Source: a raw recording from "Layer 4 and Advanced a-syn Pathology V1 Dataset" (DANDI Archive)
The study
Alpha-synuclein preformed fibrils, which seed Lewy-like aggregates, were injected into mouse primary visual cortex (V1). Neuronal calcium was then imaged in living mice, to follow layer 4 activity 3-6 months after injection and, in another mouse line, activity at an advanced stage of pathology.

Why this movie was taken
It is one of many recordings in that collection, not chosen for what it shows. It is a visual stimulation run (labelled DG, read as drifting gratings) at 5 months in a Scnn1a-Cre:GCaMP8s mouse; whether it got fibrils or was a control is not stated. Two-photon imaging; GCaMP8s, mainly in layer 4 excitatory neurons, brightens when they fire and does not label aggregates. Left: fluorescence, fixed contrast. Right: same field, dF/F above each pixel's 30th percentile in the clip, black 0% to white +77%; fine speckle is noise, embossed edges are tissue motion. 150 frames, 0-59.6 s, each averaging 4 raw frames (10 Hz), so about 0.4 s apart; excerpt of a longer run, rigidly aligned and smoothed. Stimulus times and scale are not recorded; orientation may be rotated or mirrored.

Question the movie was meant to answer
Which labelled cells, if any, change in calcium during the visual stimulation run, when, and are changes shared or separate?

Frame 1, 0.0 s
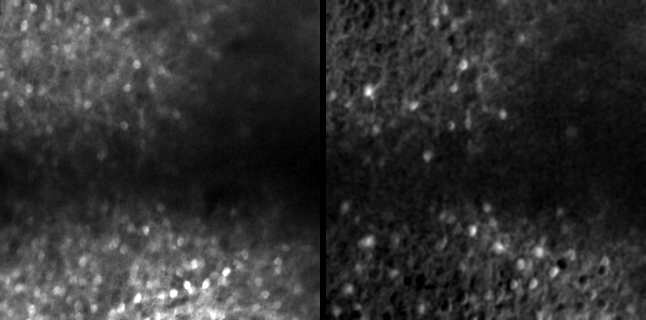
Layer 4 excitatory neurons are the main cortical target of visual thalamus, and they pass its signal through recurrent local connections and up to layer 2/3. When one fires, calcium enters through voltage-gated channels and binds GCaMP8s, which brightens quickly and fades over a few hundred milliseconds or longer, so at 0.4 s per frame a bright soma means recent spiking, probably a burst, rather than single spikes. In mouse V1, neighbouring cells often prefer different grating orientations, so a grating would be expected to recruit a scattered subset, on top of shared changes with arousal and running. Fibril-seeded alpha-synuclein could alter this excitability, but the aggregates are unlabelled and this animal's treatment is unknown.

Labelled somata lie in two populations separated by a dark band, probably the shadow of a large surface vessel that absorbs and scatters light rather than a true gap in neurons. The circuit is already active: a minority of somata on both sides stand well above their own baselines, several clustered along the near edge of the lower population, while many neighbours stay near baseline. Resting brightness is a separate matter, since it also reflects indicator level. Paired light and dark edges on some cells suggest slight tissue displacement, so those rises are less certain. Whether a grating is on cannot be told.

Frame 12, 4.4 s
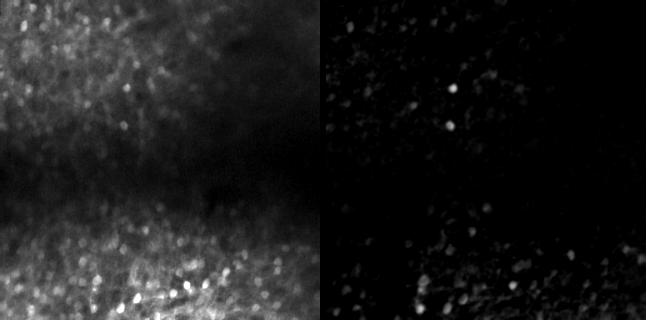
Individual layer 4 neurons fire in a staggered sequence while the shared signal falls, so separate and common changes overlap. Several cells along the near edge of the lower population that were active at the start fade over about 3 s. Deeper in that population, one neuron climbs to a peak near 2.4-2.8 s and then declines. In the upper population, one soma becomes strongly active by 1.6 s and stays up, another flares abruptly at 2.0 s and has fallen to about a third of its peak by now, and a third joins only by 3.6 s. The sustained cell probably keeps spiking, whereas the flare fits a brief burst followed by calcium clearance and indicator decay.

The diffuse signal between somata rises by about a tenth from 0.8 to 2.0 s, then drops to its lowest so far. Falling neuropil activity, perhaps with lower arousal or a grating ending, could explain this. Because the vessel shadow dims by a similar fraction, scattered light, a brightness change or a focus shift may contribute. Staggered onsets would fit different tuning, but without stimulus times they cannot show it.

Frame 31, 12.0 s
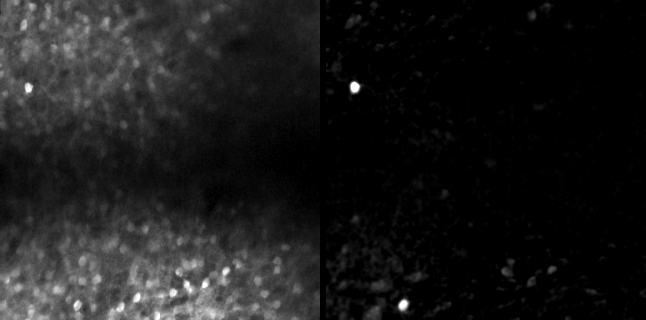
Layer 4 activity passes from one small set of neurons to another, so most of the strong signals remain cell-specific. The two upper-population somata active at 4.4 s fade at different rates: the one nearer the vessel shadow is already dimming by 6.8 s, while its neighbour stays bright to 8.0 s. Both are weak by 9.6 s and lost by 10.8 s. That is too long for indicator decay alone, implying continued spiking. In the lower population, one neuron flares at 6.8 s and fades over the next 2 s. Another rises first at 7.6 s, sags to a lower level, then surges to a second, higher peak at 10.4 s and falls close to baseline by 12.0 s, which fits two separate bursts. Meanwhile two widely separated neurons, one in each population, appear by 10.0-10.4 s and rise steeply together. They may share a stimulus preference, but one coincidence cannot show that.

The diffuse signal lifts by 10% or more at 4.8 and 8.0 s, more weakly around 5.6 s, then falls away. The vessel shadow brightens by a similar fraction and embossed edges appear, so tissue motion, brightness or a focus shift probably contributes, perhaps alongside arousal-linked neuropil activity.

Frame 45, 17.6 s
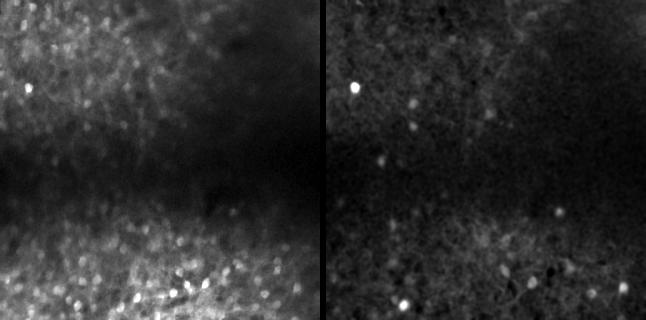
Layer 4 now adds a second, scattered ensemble while the two neurons that rose together by 12.0 s stay strongly active. Both are still bright at 17.6 s, so they probably keep firing or burst repeatedly. The upper one dims briefly at 14.8 s while its lower partner does not, so their courses match in the large but not in every detail; shared drive is more plausible, though not proven. Two cells in the upper population flare at 12.8 s and are much weaker by 14.0 s, which fits brief bursts.

By 15.6 s at least five other somata are raised: a neighbouring pair in the upper population, one within the vessel shadow, one at its far edge and one deep in the lower population. The pair and the shadow cell were already faint at 14.8 s. All five remain visible at 16.8 s, when the diffuse signal falls, so their rises are cell-specific. A grating recruiting similarly tuned cells could explain this, as could spontaneous coactivity.

At 17.6 s the diffuse signal lifts by about 12% in both populations above baseline, and relative to its own dim level the shadow rises at least as much. The lift therefore cannot be assigned to local neuropil: out-of-focus neuropil light, brightness or focus would all fit.

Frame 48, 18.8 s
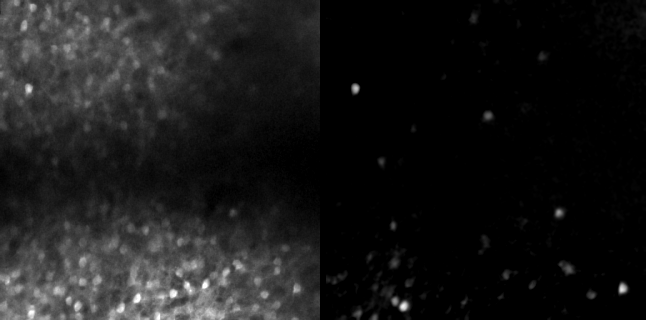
The second ensemble is breaking up cell by cell while the shared signal collapses, so some layer 4 neurons keep firing as others stop. The neighbouring pair in the upper population fades first: one is nearly lost by 18.4 s and the other is only a trace by 18.8 s, which fits calcium clearance and indicator decay after spiking ends. The shadow cell weakens. By contrast, the cell deep in the lower population rises again to a peak at 18.4 s and the cell at the shadow's far edge strengthens slightly, so both must have spiked anew. An upper-population soma near the shadow, which joined at 17.6 s, stays raised. The two neurons that rose together both remain active, though the upper one dims more clearly, so their parallel course is loosening.

The diffuse signal falls mostly by 18.0 s in the upper population but lingers in the lower population, and proportionally in the shadow, until after 18.4 s. Waning neuropil activity could explain this; however, the shadow's share in it and the patchy lower signals at 18.8 s suggest some brightness, motion or focus change.

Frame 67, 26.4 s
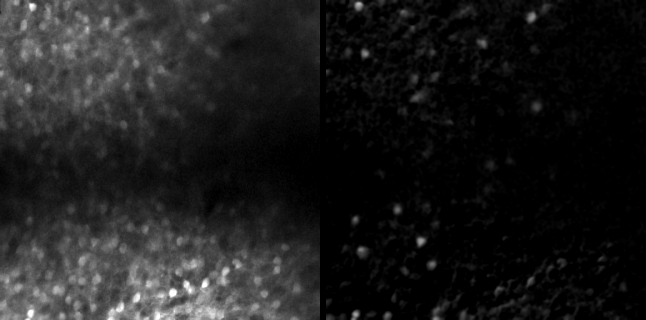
Layer 4 replaces its active set again, with the second ensemble ending and a third spanning both populations. Of the older cells, the deep neuron at the far side of the lower population declines from 18.8 s and is lost by about 21 s, and the cell at the shadow's far edge follows by 22 s. The upper member of the long-lasting pair brightens again at 19.6-20.0 s, fitting a further burst, then drops by 22.4 s; its lower partner declines more slowly and is lost only by 25.6 s. Another lower neuron climbs to a peak at 21.2 s and stays bright to 24.0 s, probably through repeated spiking, then weakens.

At 22.4-22.8 s several somata in both populations rise almost together, more than random alignment of these cells would readily give, and others follow by 24.0 s. Many persist to 26.4 s. Shared drive such as a new grating is therefore plausible, but spontaneous coactivity fits too, and a slight tissue shift at that moment makes the weakest of these rises uncertain.

The diffuse signal rises across both populations and the shadow at 21.2 s and again at 25.2 s. Neuropil activity may contribute, but the shadow's share and dark soma-shaped patches point to brightness change and tissue displacement. The new cells outlast the second lift, so their rises are cell-specific.

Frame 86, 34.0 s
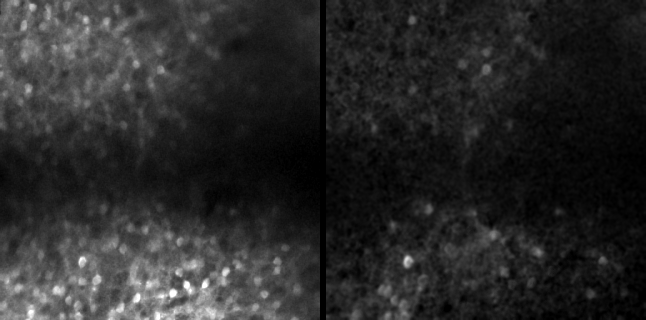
Layer 4 turns over its active set again, the third ensemble giving way to a fourth around a sharp dip in the shared signal. At 27.6 s several third-set neurons are still firing, notably one in each population. By 28.8 s almost the whole field is at or below baseline, with only the strongest somata faintly visible. Because the vessel shadow dims too, a focus or brightness change may add to any fall in neuropil activity.

By 30.4 s the old set is lost and the diffuse signal has rebounded. Dark soma-shaped patches could be cells not sharing that rise, or displaced tissue. New neurons stand above it; one upper soma and one at the lower population's near edge stay raised through 32.8 s, probably by repeated spiking, then weaken. Other lower neurons join by 32.8 s, and one lower neuron flares by 34.0 s, so recruitment is staggered. A thin vertical streak in the shadow at 34.0 s may be a dendrite or a focus shift.

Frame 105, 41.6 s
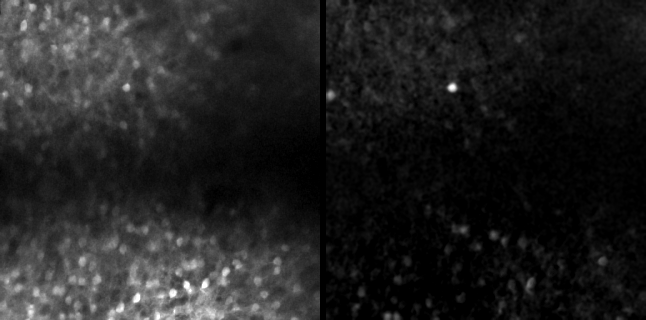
Layer 4 shifts to a fifth active set while one fourth-set neuron winds down slowly. The lower neuron that flared at 34.0 s dims unevenly, with a small rise again at 36.4 s, and is only a trace by 41.6 s; over about 7 s that is too slow for indicator decay alone, so it probably kept spiking at a falling rate. The upper soma active at 34.0 s fades by 39.2 s.

Near it, another upper neuron is raised at 36.4 s, weakens at 37.6 s, then becomes strongly active by 38.4 s and stays so to 41.6 s, fitting a weak burst followed by sustained firing. A distant upper cell flares at 40.4 s, outshines it at 40.8 s and has lost more than half its rise by 41.6 s, a brief burst beside a long one. In the lower population, one of two adjoining near-edge cells peaks at 37.6 s and again at 40.4 s, when near-edge neighbours join. Most are already weaker at 41.6 s, so this brief coactivity could reflect shared drive.

The diffuse signal dips field-wide at 35.2-35.6, 37.6 and 40.8 s and peaks at 40.0 s, shadow included, so focus or brightness may contribute; somata that stand out in the dips have cell-specific rises.

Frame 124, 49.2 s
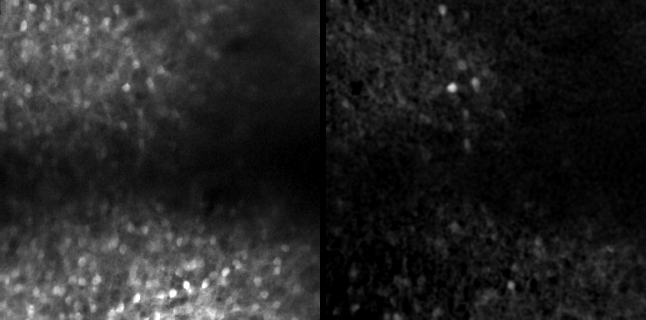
Layer 4 replaces its fifth set piecemeal, and two neighbouring upper neurons have distinctly different calcium courses. The strongest cell at 41.6 s declines unevenly and is lost by about 47 s, then becomes strongly active again by 48.8-49.2 s, so it must have resumed spiking. Its neighbour is inconspicuous at 45.6 s, flares at 46.0 s, peaks at 46.8 s and has lost about two thirds of its rise by 49.2 s. Different tuning could explain this, but so could spontaneous bursting.

In the lower population, one neuron flares at 42.4 s together with a weaker cell elsewhere in that population; it drops within about a second, partly recovers at 44.4 s and is weak by 45.6 s. Another shows two small rises at 42.4 and 44.4 s, then jumps to a strong peak at 46.0-46.8 s and weakens, which fits weak bursts followed by a stronger one. A small group stays raised from 44.0 to 46.8 s, but most of it is gone by 49.2 s.

A small elongated structure at the shadow's edge brightens at 42.4, 44.4 and 46.0 s and fades between; because these are also moments when the whole field lifts, it could be an active cell or dendrite or partly a focus shift. The diffuse signal also lifts at 47.6 s and, mildly, at 49.2 s, and dips at 42.8-43.6, 45.2 and 47.2 s, shadow included, so brightness or focus may contribute.

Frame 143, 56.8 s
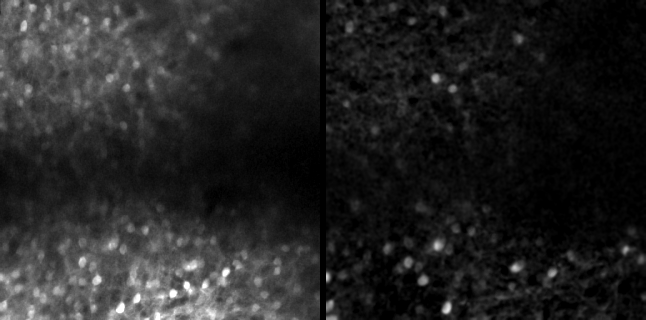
Layer 4 passes through a sparse phase and then recruits a new ensemble, mostly in the lower population. From about 50 to 52.8 s few somata stand out. A field-wide lift at 50.8 s, shadow included, has subsided to about baseline by 51.6 s, so it probably involves brightness or focus as well as any neuropil activity. One lower neuron still flares through this phase, peaking at 51.2 s, so the circuit is not silent. The strongest upper neuron at 49.2 s has faded by 51.6 s, but it is strongly active again from 52.8 to 54.4 s, which fits repeated bursts. As it weakens at 55.6 s, a close neighbour flares and stays bright, so these two also follow different courses.

In the lower population, several neurons are raised by 54.4 s, including two adjoining cells: one fades by 55.6 s while the other is still strong at 56.8 s. More cells join at 55.6 s, and another rises by 56.8 s as an earlier one dims. The diffuse signal peaks at 55.2-55.6 s, then drops while these somata persist, so their rises are cell-specific. Shared drive, perhaps a grating, could explain the clustered but staggered recruitment, as could spontaneous coactivity.

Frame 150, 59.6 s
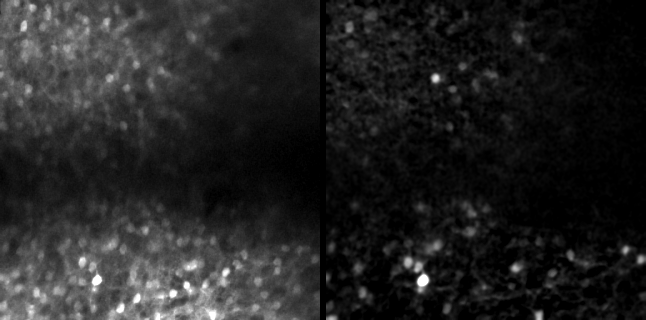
Layer 4 ends the clip with its latest ensemble broadening in the lower population before it thins, with one neuron dominating. The number of clearly raised lower somata grows to a maximum around 57.6-58.0 s and then falls by about a third, though many are still up at 59.6 s. One lower neuron, only moderately raised at 56.8 s, jumps to the top of the display range by 57.6 s and stays there to 59.6 s, so it probably keeps firing. Fine processes near it may be its dendrites. Two close neighbours fluctuate, then stand out at 59.6 s, while other lower neurons that were strong at 56.8 s weaken. A small near-edge group joins by 57.6 s, and another neuron at the lower field margin appears by 58.4 s and persists.

Of two close upper neurons, one fades after 57.2 s while the other dips at 58.0 s and then surges to its peak at 58.8 s, again separating their courses. Another upper cell flares at 58.4 s and is weak by 58.8 s.

The diffuse signal peaks at 58.4 s and collapses at 58.8 s, shadow included, so focus or brightness may contribute. The strongest somata persist through it, so their rises are cell-specific; without stimulus times, tuning cannot be separated from spontaneous firing.

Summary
Layer 4 excitatory neurons receive visual thalamic input and share it through recurrent connections; spiking admits calcium, which GCaMP8s reports. Throughout this minute, small, scattered sets of neurons took turns being active on both sides of a probable vessel shadow. An initial set faded over the first several seconds. Two distant neurons, one in each population, rose together from 10.0 s and stayed strong for about 10 s, while a second ensemble formed around 15.6 s and broke up from 18.4 s. A third set, several of whose members rose together at 22.4-22.8 s, lasted past 26.4 s, and others followed around 30-33 s, 38-41 s and 42-47 s. After a sparse phase from about 50 to 52.8 s, mainly lower neurons were recruited from 54.4 s; the ensemble was largest around 58 s and many cells were still raised at 59.6 s, with one dominating. Some neurons flared for a second or two; others stayed raised for several seconds, probably by continued spiking. Diffuse signal rose and fell beneath this, often by 10-15% from one frame to the next and by at least as large a fraction in the vessel shadow, so neuropil activity cannot be separated from brightness, motion or focus changes.

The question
Partly answered. Many labelled somata change calcium, but only a minority at once. The changes are mostly separate: different cells stand out at 0.0, 17.6, 26.4, 49.2 and 59.6 s, and the strongest persist when diffuse signal falls (16.8, 58.8 s). Some are shared, such as the distant pair from 10.0 to about 21 s and the groups at 15.6, 22.8 and 54.4-58 s. Field-wide changes, such as the dip at 28.4-28.8 s and the lift at 50.8 s, include the shadow, so they are weak evidence of shared neural activity. A spontaneous-activity clip of the same mouse, recorded at 4 months, shows a similar fraction of cells active at once and a similar turnover, so turnover alone does not point to the gratings. Without stimulus times, the movie cannot show that gratings drove any change, nor reveal tuning or an effect of fibrils.

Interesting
1. Two neighbouring upper neurons follow different courses: one has nearly faded when the other flares at 46.0 s, and the first returns at 48.8 s. Intermixed tuning, as is usual across mouse V1 (PMC5078743), or independent bursting could explain this. The separation is clear, its cause uncertain. Aligning repeated trials to grating orientation, with neuropil subtraction, would test it.

2. Some neurons remain active far longer than indicator decay allows: the distant pair stays up for about 10 s on closely matching courses, and one lower cell winds down over about 7 s from 34.0 s. Prolonged visual drive, recurrent excitation or abnormal excitability could sustain them. Similarly long episodes occur in this mouse's spontaneous clip, so gratings may not be needed. Fibril injection raised spontaneous activity and synchrony in layer 2/3 of somatosensory cortex in other work (PMC8643497), but this animal's treatment is unknown. I am fairly confident of repeated spiking, but not of any link to pathology. Simultaneous electrical recording, blank-screen runs and comparison with control mice would help.

3. Several of the brightest lower somata show little dF/F at any time, while others equally bright have large transients. High indicator expression is likeliest for the quiet ones; raised resting calcium or tonic firing, hidden by the percentile baseline, is possible. I am moderately sure of the pattern only. Lifetime imaging with a calcium-sensitive lifetime indicator, a co-expressed calcium-insensitive marker and post-mortem aggregate staining matched to these cells could separate these.

